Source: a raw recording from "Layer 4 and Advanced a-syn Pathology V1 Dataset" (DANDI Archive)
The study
Alpha-synuclein preformed fibrils, which seed Lewy-like aggregates, were injected into mouse primary visual cortex (V1). Neuronal calcium was then imaged in vivo, in layer 4 at 3-6 months and in another mouse line at a later stage of pathology.

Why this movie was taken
It is one of many runs collected to follow V1 activity after injection; nobody chose it for what it shows. It is a spontaneous activity run in live Scnn1a-Cre:GCaMP8s mouse 1805, 300 µm deep, 3 months after injection. The file does not say whether this mouse got fibrils or was a control. GCaMP8s, mainly in layer 4 excitatory neurons, brightens when they fire; it does not label aggregates. Left: two-photon fluorescence. Right: rise above each pixel's 30th percentile in this clip, black 0% to white +94%; fine speckle is noise and embossed edges are tissue motion. Imaged at 10 Hz; four raw frames are averaged per movie frame (0.4 s), so fast events are blurred. The clip is 59.6 s from the middle of the run (raw frames 1440-2039 of 3000), rigidly aligned and smoothed. Scale not recorded; the view may be rotated or mirrored.

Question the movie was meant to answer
What spontaneous calcium activity, if any, do the labelled neurons show, where and when?

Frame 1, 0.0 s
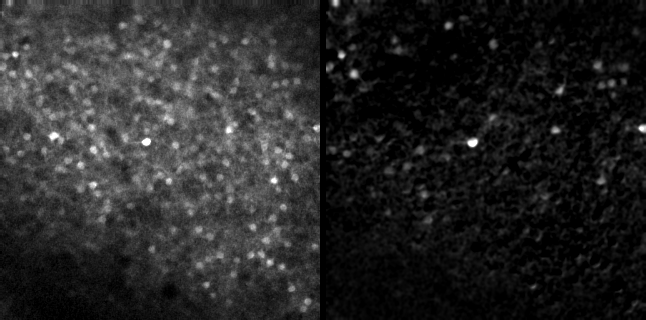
The tissue is layer 4 of mouse primary visual cortex, where small excitatory neurons sit packed together in a mesh of dendrites and axons. They normally receive visual thalamic input and strong recurrent input from each other, and pass activity mainly to layer 2/3. When one fires, voltage-gated channels admit calcium, which GCaMP8s binds and brightens, so each lit soma reports recent spiking, and the hazy signal between somata is pooled neuropil. The run probes activity arising without a driven stimulus, set by recurrent input, thalamic drive and arousal. Alpha-synuclein aggregates could alter it by disturbing synapses, but this animal's treatment is unknown and aggregates are unlabelled.

At this moment the network is sparsely active. One neuron near the middle is well above its own baseline, another at the edge of the field is similarly raised, and a few scattered cells, including two neighbours near the opposite edge, show moderate rises. Most labelled somata stay near baseline. Resting brightness is a poor guide to firing: one of the brightest somata, on the same side as that pair, shows almost no rise, probably because it holds more indicator or has higher resting calcium. A single frame cannot show whether the active cells have just fired or are decaying from earlier spikes.

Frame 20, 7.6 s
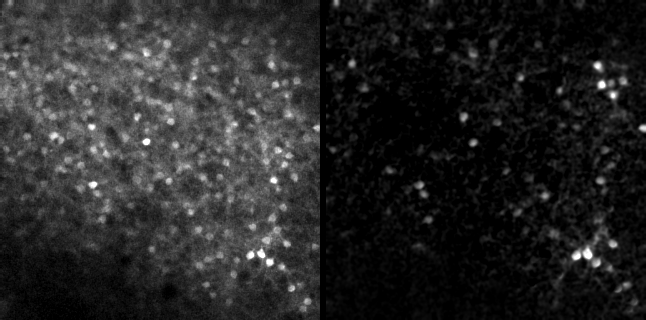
Layer 4 activity moves between small groups of neurons rather than rising everywhere at once. A tight group near one corner of the field is recruited in steps: several of its somata are already moderately raised by 6.4-6.8 s, then two touching somata jump to become the brightest at 7.6 s, as thin processes and local neuropil light up around them. A second group, farther along the same side, was active at about 1.2 s, fell quiet by 4 s and is active again now. Neighbours probably fire together because they share thalamic or recurrent input, though spatial proximity alone cannot show they are connected.

Other cells act independently. One neuron between the two groups rose by 2.4 s, held near its maximum until about 4.8 s and declined over the next few seconds. Because GCaMP8s usually decays in well under a second after brief firing (PMC10060165), this probably reflects continued spiking. The central neuron dips and recovers more than once, suggesting repeated bursts, while many somata remain near baseline.

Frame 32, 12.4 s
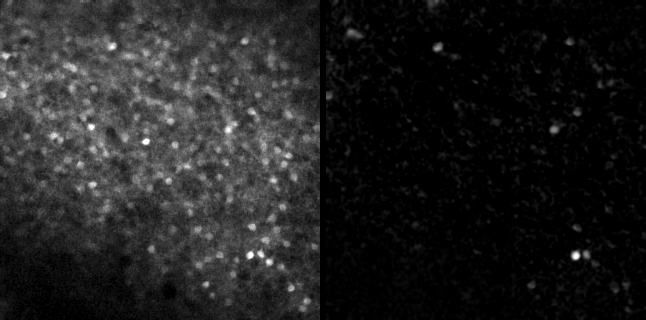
The network is settling from the clustered activity at 7.6 s into a quieter state, and its neurons leave that state at different rates. In the corner group, the surrounding cells, local neuropil and fine processes fade within about a second, consistent with local synaptic drive ending. Two adjacent somata outlast them: one stays strongly raised throughout while its neighbour weakens, so even close neighbours do not share one time course. The second group declines gradually and is almost quiet by 12.4 s. That is slow for the indicator alone, so firing probably tapers, though slow calcium clearance could contribute.

Other neurons take over singly. A cell far from both groups rises by 8.4 s and stays raised, and two between the groups become clear by 11.6 s. Sustained firing is the likely explanation, but a slight focus shift could mimic some of these steady changes. The central neuron fades to near baseline, with no field-wide event.

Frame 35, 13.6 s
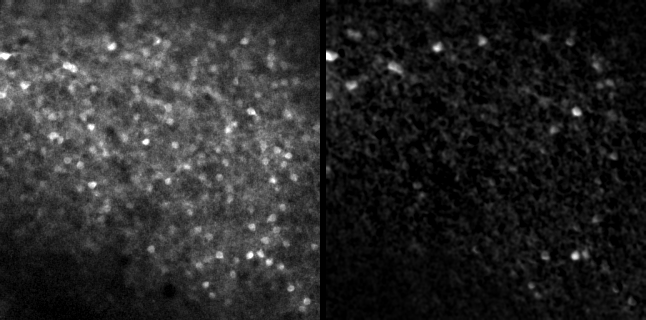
Layer 4 leaves its quiet state as a new set of neurons, across the field from the earlier corner group, becomes active. A cell at the edge begins to rise by 12.8 s and is strong by 13.2 s. A neighbour joins at 13.2 s, while an elongated profile nearby, perhaps two touching somata, builds more slowly to 13.6 s. Another soma farther along appears over the same interval. Staggered onsets suggest shared input recruiting cells at different rates, but 0.4 s sampling cannot establish who drives whom.

Between these somata, a weak diffuse rise of roughly 3-9% spreads over the whole field. As a fraction of its own brightness, even the sparsely labelled corner rises as much as the rest, although the display damps dim tissue there. Such an even rise could be pooled synaptic and axonal activity, perhaps with arousal, but a small focus change or a global change in collected light would look similar. Most somata still do not stand out. Of the two cells that lit singly by 11.6 s, one strengthens and the other fades, while the corner pair stays raised, so local firing histories persist beneath the broader change.

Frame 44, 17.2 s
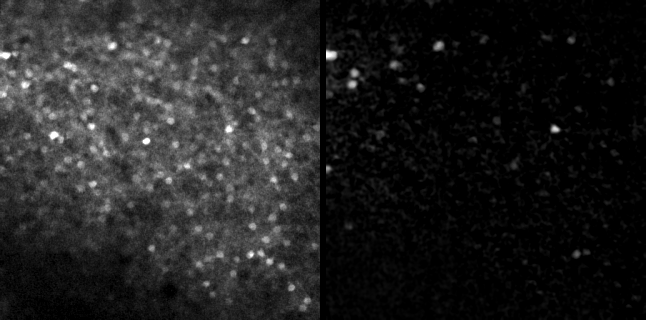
The broad diffuse rise does not last, while part of the newly recruited group stays active. Diffuse signal falls to near baseline by 15.2 s, returns briefly around 16.0 s and fades again. Several somata brighten with that second rise, which could reflect another pulse of shared input or arousal, but directional texture across the tissue suggests that movement contributes.

The edge neuron stays raised throughout, as does the neuron farther along that first lit at 8.4 s, so both probably keep firing. The newer soma beyond it rebounds at 16.0 s and then drops to a weak rise by 17.2 s. The edge cell's neighbour dims, then rebounds strongly by 16.0 s, and a soma touching it climbs gradually to join by 16.8 s. The elongated profile waxes and wanes.

Farther across the field, one of two nearby neurons collapses from strong to weak within 0.8 s, as expected once spiking stops. The other dips at 16.0 s, then becomes much brighter by 17.2 s, against the neuropil trend, which favours its own burst. The long-active corner pair finally fades, ending most of that earlier episode.

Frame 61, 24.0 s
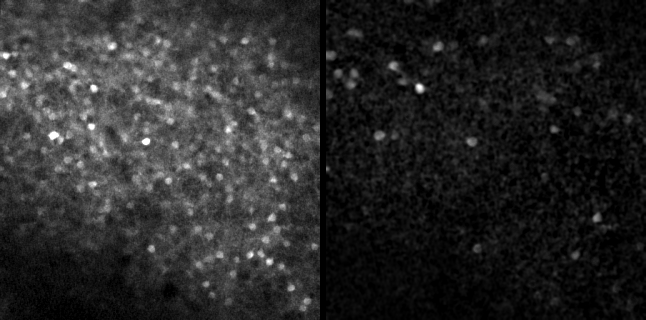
Layer 4 activity passes from the edge group to other cells by gradual, staggered turnover. The edge neuron stays strong to about 19 s, dims by half near 21 s, rebounds at 21.6 s and is weak by 24.0 s, so its firing waxes before it tapers. The touching pair separates: one soma fades by 19.6 s while its partner persists another two seconds before dropping. Just inside them, a neuron climbs unevenly from about 19 s and then jumps at 23.6 s to become the brightest responder at 24.0 s. That course probably reflects a slowly increasing firing rate capped by a stronger burst.

The isolated neuron across the field fires for over four seconds and declines after 21.6 s. At the far side, one soma lights only near 18.4 s, whereas others rise by 19.6 s and fade over several seconds, so brief and prolonged episodes coexist.

A bright soma near the middle becomes active around 20.8 s, dims, then returns at 24.0 s. Weak diffuse neuropil rises accompany both episodes, perhaps reflecting shared synaptic input or arousal, though focus drift could contribute. No synchronous somatic event appears.

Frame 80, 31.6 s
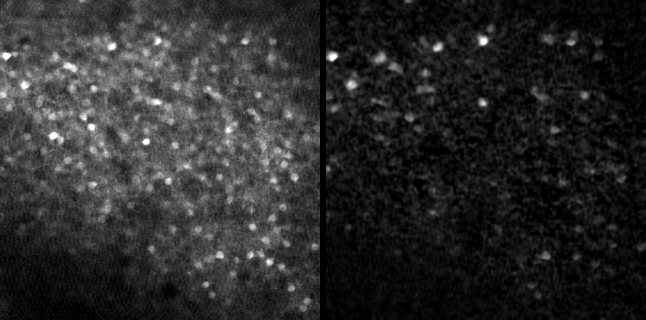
Layer 4 keeps its activity concentrated on the edge-group side of the field, but which neurons carry it changes. The neuron that ramped up to 24.0 s peaks around 25.2 s, then declines in steps to about a third of its peak by 31.6 s, so its firing probably tapers rather than stopping abruptly. Another neuron along the same side, only weakly raised until 27.2 s, is strong by 28.4 s and stays so, while a soma between them remains raised throughout, suggesting continued firing. The edge neuron fires again from 26.8 to 28 s, dips, and is bright once more at 31.6 s, a repeated bursting pattern.

Across the field, two neurons flash near 25.6 s while diffuse signal is raised everywhere, and another is raised at 27.2-28.0 s and weak by 29.2 s, all consistent with short bursts. The central soma fades by 28.0-28.8 s.

At 31.6 s two more somata brighten sharply, probably through new firing, but diffuse signal rises across the field at the same time and stretched profiles nearby indicate tissue movement, so other smaller rises there are uncertain. No network-wide event occurs.

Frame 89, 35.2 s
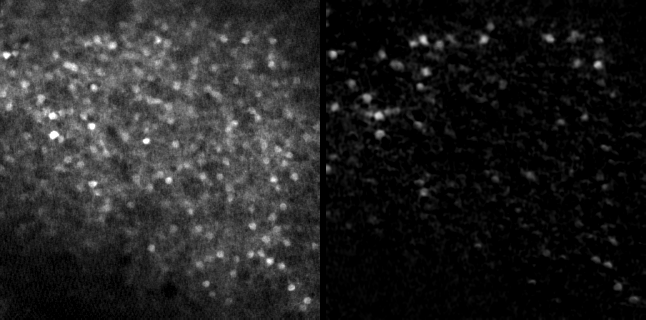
Layer 4 recruits a compact new group just inward of the edge neurons, while the earlier active cells wind down. One soma in the group rises by 32.8 s. A second, faint then, is clear by 33.6 s, when a third joins, and all three are strong by 34.0 s. The staggered onsets fit shared thalamic or recurrent input reaching cells with different thresholds, though proximity does not prove connection. The first of them was already bright at rest while only weakly raised at 31.6 s, so high resting signal does not mean a cell is unresponsive. Its rise and the third cell's weaken by 35.2 s, as the second persists.

The edge neuron and its neighbour taper from about 33 s, probably as firing slows, and one of the somata that brightened at 31.6 s fades by 33.6 s. Nearby, one of two adjacent neurons strengthens to 34.0 s and the other drops by 34.4 s, again showing separate firing histories. A far-side cell flashes near 32.8 s, a likely short burst, and a neuron of the second group, quiet since about 15 s apart from small rises, is bright again at 35.2 s. Directional texture at 34.4 and 35.2 s indicates movement, so the faint crescent-shaped rises in the far corner are not convincing activity.

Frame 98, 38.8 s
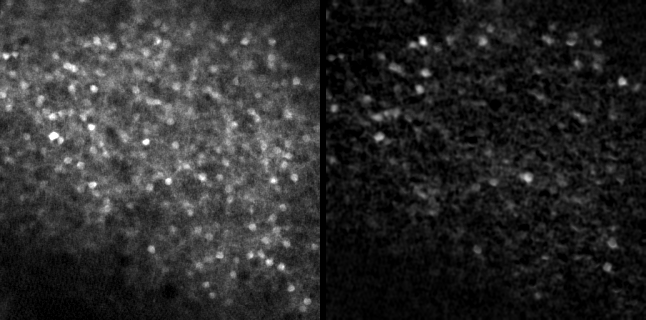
Layer 4 drops into a short lull, then becomes active again through a few individual neurons. By 36.0-36.4 s most somatic rises have weakened and diffuse neuropil is near baseline, consistent with a brief fall in shared drive. In the compact inner group, the neuron still strong at 35.2 s fades within 0.8 s, as expected once spiking stops. Its neighbour with high resting brightness rebounds by 37.6 s and eases by 38.8 s, probably a second burst. One soma along the same side stays raised even through the lull, so it probably keeps firing while shared drive falls.

Another soma nearby is weak until 36.8 s but strong by 37.6 s. Two well-separated neurons, one toward the middle and one near the opposite edge, start at about 38.4 s and are bright by 38.8 s. Neuropil also rises gradually from 36.8 s, perhaps through returning synaptic input or arousal, though movement or focus could contribute. Most somata still do not join.

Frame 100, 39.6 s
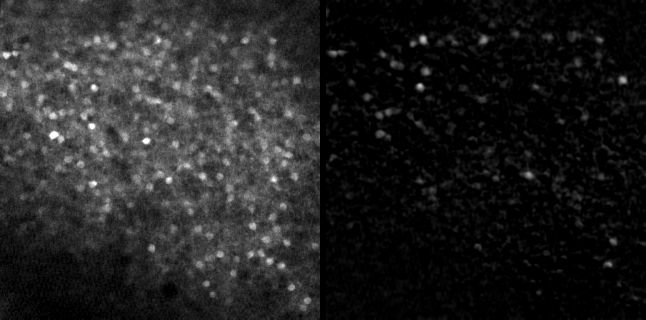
The shared rise that followed the lull is short-lived in layer 4. Diffuse neuropil is still raised at 39.2 s but falls to near baseline by 39.6 s, and many weak somatic rises fade with it. This probably reflects a drop in common synaptic input or arousal. A small focus change could also dim much of the field at once, although many somata stay sharp and bright in the raw fluorescence.

Individual neurons do not all follow that drop. The neuron toward the middle holds through 39.2 s and then weakens, consistent with a burst of about a second ending, while the one near the opposite edge stays clearly raised and probably keeps firing. On the edge-group side, the neuron with high resting brightness continues to ease, but another soma nearby strengthens by 39.2 s and stays bright as the neuropil falls. That favours its own spiking over contamination from surrounding signal. No new group is recruited.

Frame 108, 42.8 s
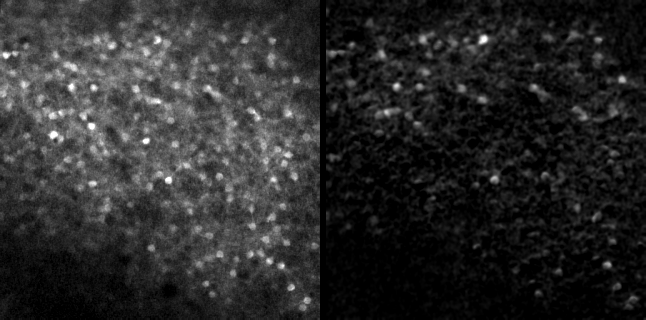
Layer 4's shared drive comes and goes within seconds, while individual neurons start and stop on their own schedules. Diffuse neuropil rises at 40.8-41.2 s, mainly along the border that joins the edge-group side to the opposite edge, with little change in the rest of the field; it falls to near baseline at 41.6 s and returns by 42.4-42.8 s. A rise confined to one strip fits local synaptic input better than a field-wide change in light or arousal, although small movements could still contribute.

On the edge-group side, the soma that stayed bright through the earlier neuropil drop remains strong to 41.2 s, then weakens, so its firing probably tapers. The neuron with high resting brightness partly rebounds at 40.4-40.8 s and is nearly quiet by 42.4 s. Beside the tapering soma, another neuron emerges at 42.4 s and is bright by 42.8 s. A moderately raised cell farther along brightens abruptly at 42.8 s, probably in a new burst.

The neuron near the opposite edge fades by 40.8 s and rebounds by 42.4 s, so its firing was intermittent. A soma near the middle also appears abruptly at 42.8 s, but most cells still do not join.

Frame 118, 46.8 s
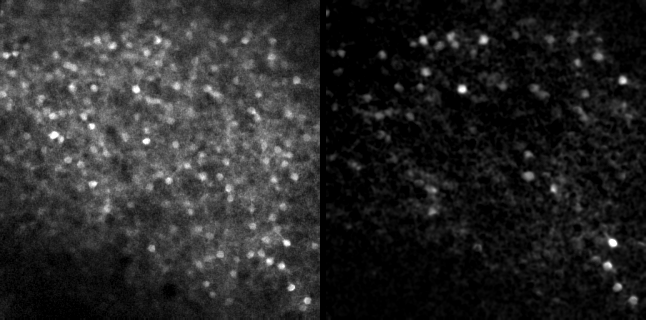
Layer 4 enters its broadest recruitment so far, without becoming a single synchronous event. The number of clearly raised somata climbs to about a third of the responsive cells at 44.0 s and again at 45.6 s. Diffuse signal reaches its highest level yet at 44.0 s, eases by 44.4 s, and remains raised with a second peak near 46 s, so a sustained increase in shared input or arousal probably supports these somata, although focus or collected light could add to the haze.

The firing has local structure. Between the edge group and the middle, a moderately raised soma climbs from 44.0 s, becomes the strongest responder by 45.6 s and is still bright at 46.8 s, far above its surroundings, favouring its own sustained spiking. The cell that brightened abruptly at 42.8 s also keeps firing, while the middle soma falls to about half by 43.6 s and lingers. A small cluster bordering the sparsely labelled corner joins from 44.0 s.

In the distant corner, three weakly active neurons mostly subside by 44.8 s as a fourth beside them starts up. It strengthens by 45.6 s while the others return, and all four are clearly raised by 46.8 s. Shared input could explain this, but their staggered histories show no single trigger.

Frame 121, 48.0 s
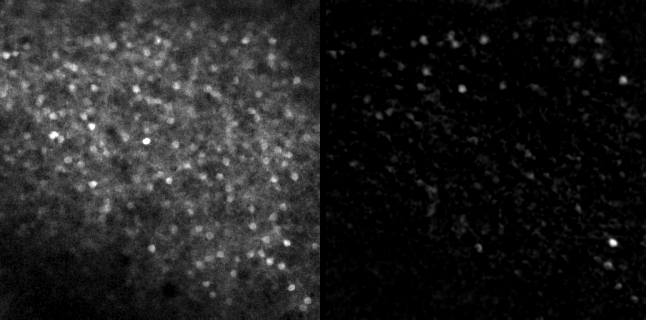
Layer 4 slides from the two-sided firing at 46.8 s into another lull, with cells leaving at different rates. Diffuse neuropil rises weakly at 47.2 s, then drops to near baseline by 48.0 s, and many somatic rises shrink with it. This probably reflects waning shared synaptic input or arousal, though a slight focus change could dim many cells together.

In the distant corner, the four neurons separate: one stays strong throughout and probably keeps spiking, while the other three weaken, two of them already by 47.2 s. Their concurrent firing therefore did not bind them to a common ending. Between that corner and the middle, three somata also subside; one declines from 47.2 s, and the other two persist to 47.6 s before nearly vanishing.

The former strongest responder, between the edge group and the middle, falls to a moderate rise, so its long episode is probably tapering. A neuron near the opposite edge dims similarly but stays clearly raised. No new group is recruited.

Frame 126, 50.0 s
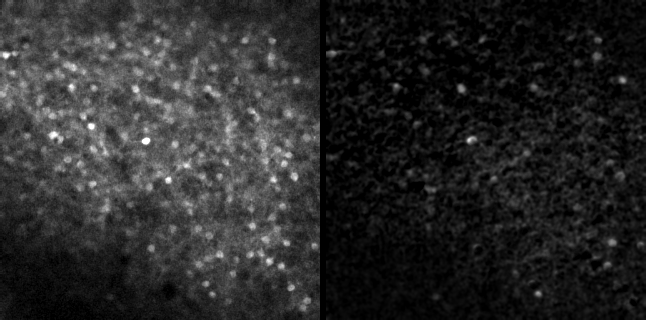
Layer 4 comes out of the lull with a broad rise in diffuse signal but little extra somatic firing. Diffuse signal keeps falling to 48.8 s, its lowest point so far and below the usual baseline across the whole field, then rises by 49.2 s and stays up through 50.0 s, by then strongest on the distant-corner side. Returning synaptic input or arousal could explain this regional rise, but crescent and ring textures at 49.6-50.0 s show that tissue movement has resumed, so a focus change probably contributes.

Somata do not simply follow the rise. The strong distant-corner neuron declines gradually to a moderate level, probably as firing tapers, while its neighbour holds, then weakens. Several weakly raised cells on the edge-group side fade even as neuropil rises. The long-active neuron between the edge group and the middle stays moderately raised, so its firing probably continues.

One cell near the sparsely labelled corner appears at 49.2 s and persists, a likely new episode. The bright central soma rises sharply at 50.0 s, probably by spiking, though its lopsided rise suggests movement adds to it.

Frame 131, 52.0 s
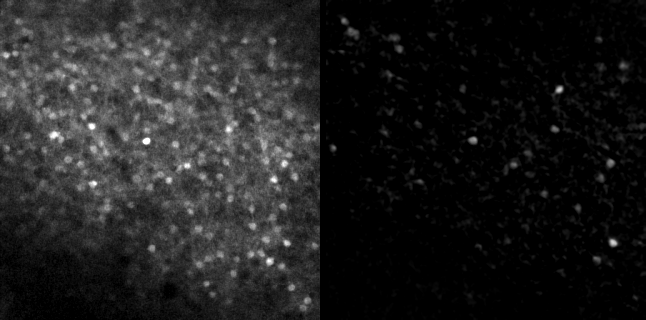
Layer 4 swaps one active ensemble for another. The edge-group-side neurons that carried activity for most of the clip fall toward baseline, while many cells active in the opening seconds return: the twenty most active then average about 20% above baseline at 50.4-52.0 s, up from 3% just before, as the remaining responders decline. Tissue movement also increased in both periods, so a shared behavioural state may favour this ensemble; a focus change could contribute, though vessel profiles look unchanged. Diffuse signal stays raised through 51.2 s and falls below baseline by 52.0 s.

In the distant corner, one moderately raised neuron climbs to a peak at 50.8 s, probably with faster spiking. A short process beside it brightens at 50.8-51.2 s, probably a proximal dendrite carrying calcium. The soma stays raised as neuropil falls. The central soma, one of the returning cells, also stays raised, and its rise becomes round and even from 50.4 s, which strengthens the case for spiking over movement. Between them, an elongated profile flashes at 50.8 s and is weak by 51.2 s, as after a brief burst.

Toward the far side from the central soma, another returning neuron appears at 51.2 s and is strong by 51.6 s. In the corner diagonally opposite the distant-corner neuron, several nearby cells emerge with local haze over the same interval and ease by 52.0 s, perhaps sharing a local input.

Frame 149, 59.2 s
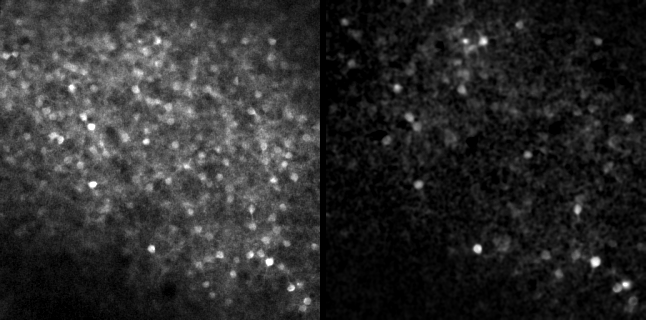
Layer 4 hands activity from one set of neurons to another, then ends the interval with its shared drive rising. The sharpest onset is at 52.4 s: a cell bordering the sparsely labelled corner goes from near baseline to about 90% within one 0.4 s step as a thin process running from it, probably a dendrite, lights up, a sign of strong spiking. A member of the first corner group fires in the same step but fades by 54.4 s, whereas the first cell declines only gradually through 59.2 s, probably as sustained firing tapers. The central soma, the late-starting cell beyond it and the distant-corner neuron also weaken by 54.4 s.

The diagonally opposite corner cells, which seemed to be easing at 52.0 s, instead strengthen, one peaking near 56.6 s. The neuron between the first two groups that fired near 4 s fires strongly again from 55 to 57 s, with moderate rises in nearby cells, and is weak by 59.2 s, while another beside the sparse corner ramps up from 55.6 s and stays strong.

Diffuse neuropil rises at 56.8 s, falls at 58.0 s and returns more strongly at 59.2 s. Two neurons then brighten with fine processes and haze around them, suggesting concentrated local synaptic and dendritic activity. Several distant-corner cells light up too, probably recruited by input or arousal, though focus change may add to the haze. Most somata still do not join.

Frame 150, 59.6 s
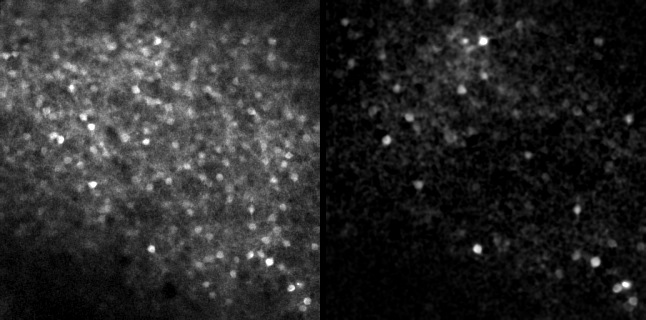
Layer 4 ends the clip in local turnover, with shared drive contracting rather than rising everywhere. Diffuse neuropil eases across much of the field but stays raised around the two neurons that lit up at 59.2 s, so synaptic activity probably persists locally there, although a focus change could also make the haze uneven. Of that pair, one soma strengthens while its partner holds about steady, and another soma a short way inward becomes clear.

Elsewhere, several moderately raised neurons dim within 0.4 s, as expected when brief firing stops, while one near them brightens sharply, probably through new spiking. The neuron that ramped up beside the sparsely labelled corner stays strong, so it probably keeps firing.

Over this minute, spontaneous activity is sparse at most moments, with brief and sustained episodes, small groups active together, weak diffuse pulses, one broad but unsynchronised recruitment near 44-47 s and a switch of active ensemble near 50 s. No moment engages all labelled somata. Without knowing this animal's treatment, none of this can be attributed to alpha-synuclein.

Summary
Layer 4 excitatory neurons combine thalamic and recurrent input. Their spikes admit calcium, which GCaMP8s reports in somata, while pooled dendrites and axons add a diffuse neuropil signal. Without a driven stimulus, this network was mostly sparsely active, with changing membership. A few scattered neurons were raised at 0.0 s. A tight corner group and a second group farther along that side were active at 7.6 s. They waned by 12.4 s, although two adjacent corner somata persisted. From 12.8 s, neurons near an edge across the field took over with staggered onsets; that side stayed the most active, with changing cells, until about 48 s. Somatic activity fell into a lull at 36.0-36.4 s, then partly returned by 38.8 s. The broadest recruitment came at 44-47 s, when about a third of the responsive somata were raised, including four distant-corner neurons by 46.8 s. After a lull at 48.0-48.8 s, many neurons from the opening seconds returned at 50.4-52.0 s as the edge-group side fell quiet. Weak diffuse pulses of 5-10% recurred, strongest at 44.0 s. At 59.2-59.6 s, a local neuropil rise surrounded active somata.

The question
Partly answered. The labelled neurons show clear spontaneous calcium activity: brief events, multi-second episodes and small neighbouring groups, spread over most of the field but rarely in the sparsely labelled corner. The best evidence is isolated neurons at 0.0, 17.2 and 52.4 s, grouped activity at 7.6 and 46.8 s, new recruitment at 13.2-13.6 s and the local group at 59.6 s. Lulls at 36.0-36.4 and 48.0-48.8 s show that activity waxes and wanes. No moment engages all labelled somata. Diffuse pulses are less certain: some, as at 13.6 s, change the whole field, sparse corner included, by a similar fraction, so focus or collected light could contribute, whereas those at 40.8 and 50.0 s are regional. Averaging to 0.4 s hides spike timing, and one minute from one animal of unknown treatment cannot reveal an alpha-synuclein effect.

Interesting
1. The ensemble of the first seconds returns at 50.4-52.0 s, after being suppressed while the edge-group side was active. Tissue jitter is greater in both periods, so behavioural state may select between ensembles. The recurrence is fairly secure, its cause is not: vessel profiles look unchanged, but a small focus shift is possible, and in other work layer 4 excitatory neurons were largely unresponsive to running in darkness (PMC5030095). Running and pupil records with a calcium-independent reference channel would test it.

2. Some somatic episodes outlast the diffuse signal. At 47.6-48.8 s it falls to its minimum while a distant-corner neuron and a few others stay raised. Individual neurons may sustain firing after shared drive falls. The mismatch is fairly secure, its cause is not. Faster volumetric imaging with cell-attached recording could separate spiking from slow calcium clearance.

3. Neighbours become active together but stop separately, as at 46.8-48.0 s. They may share input yet differ in excitability or inhibition. Confidence is moderate for the pattern and low for the mechanism. Longer recordings compared with shuffled correlations, then paired or optogenetic connectivity mapping, could test it.

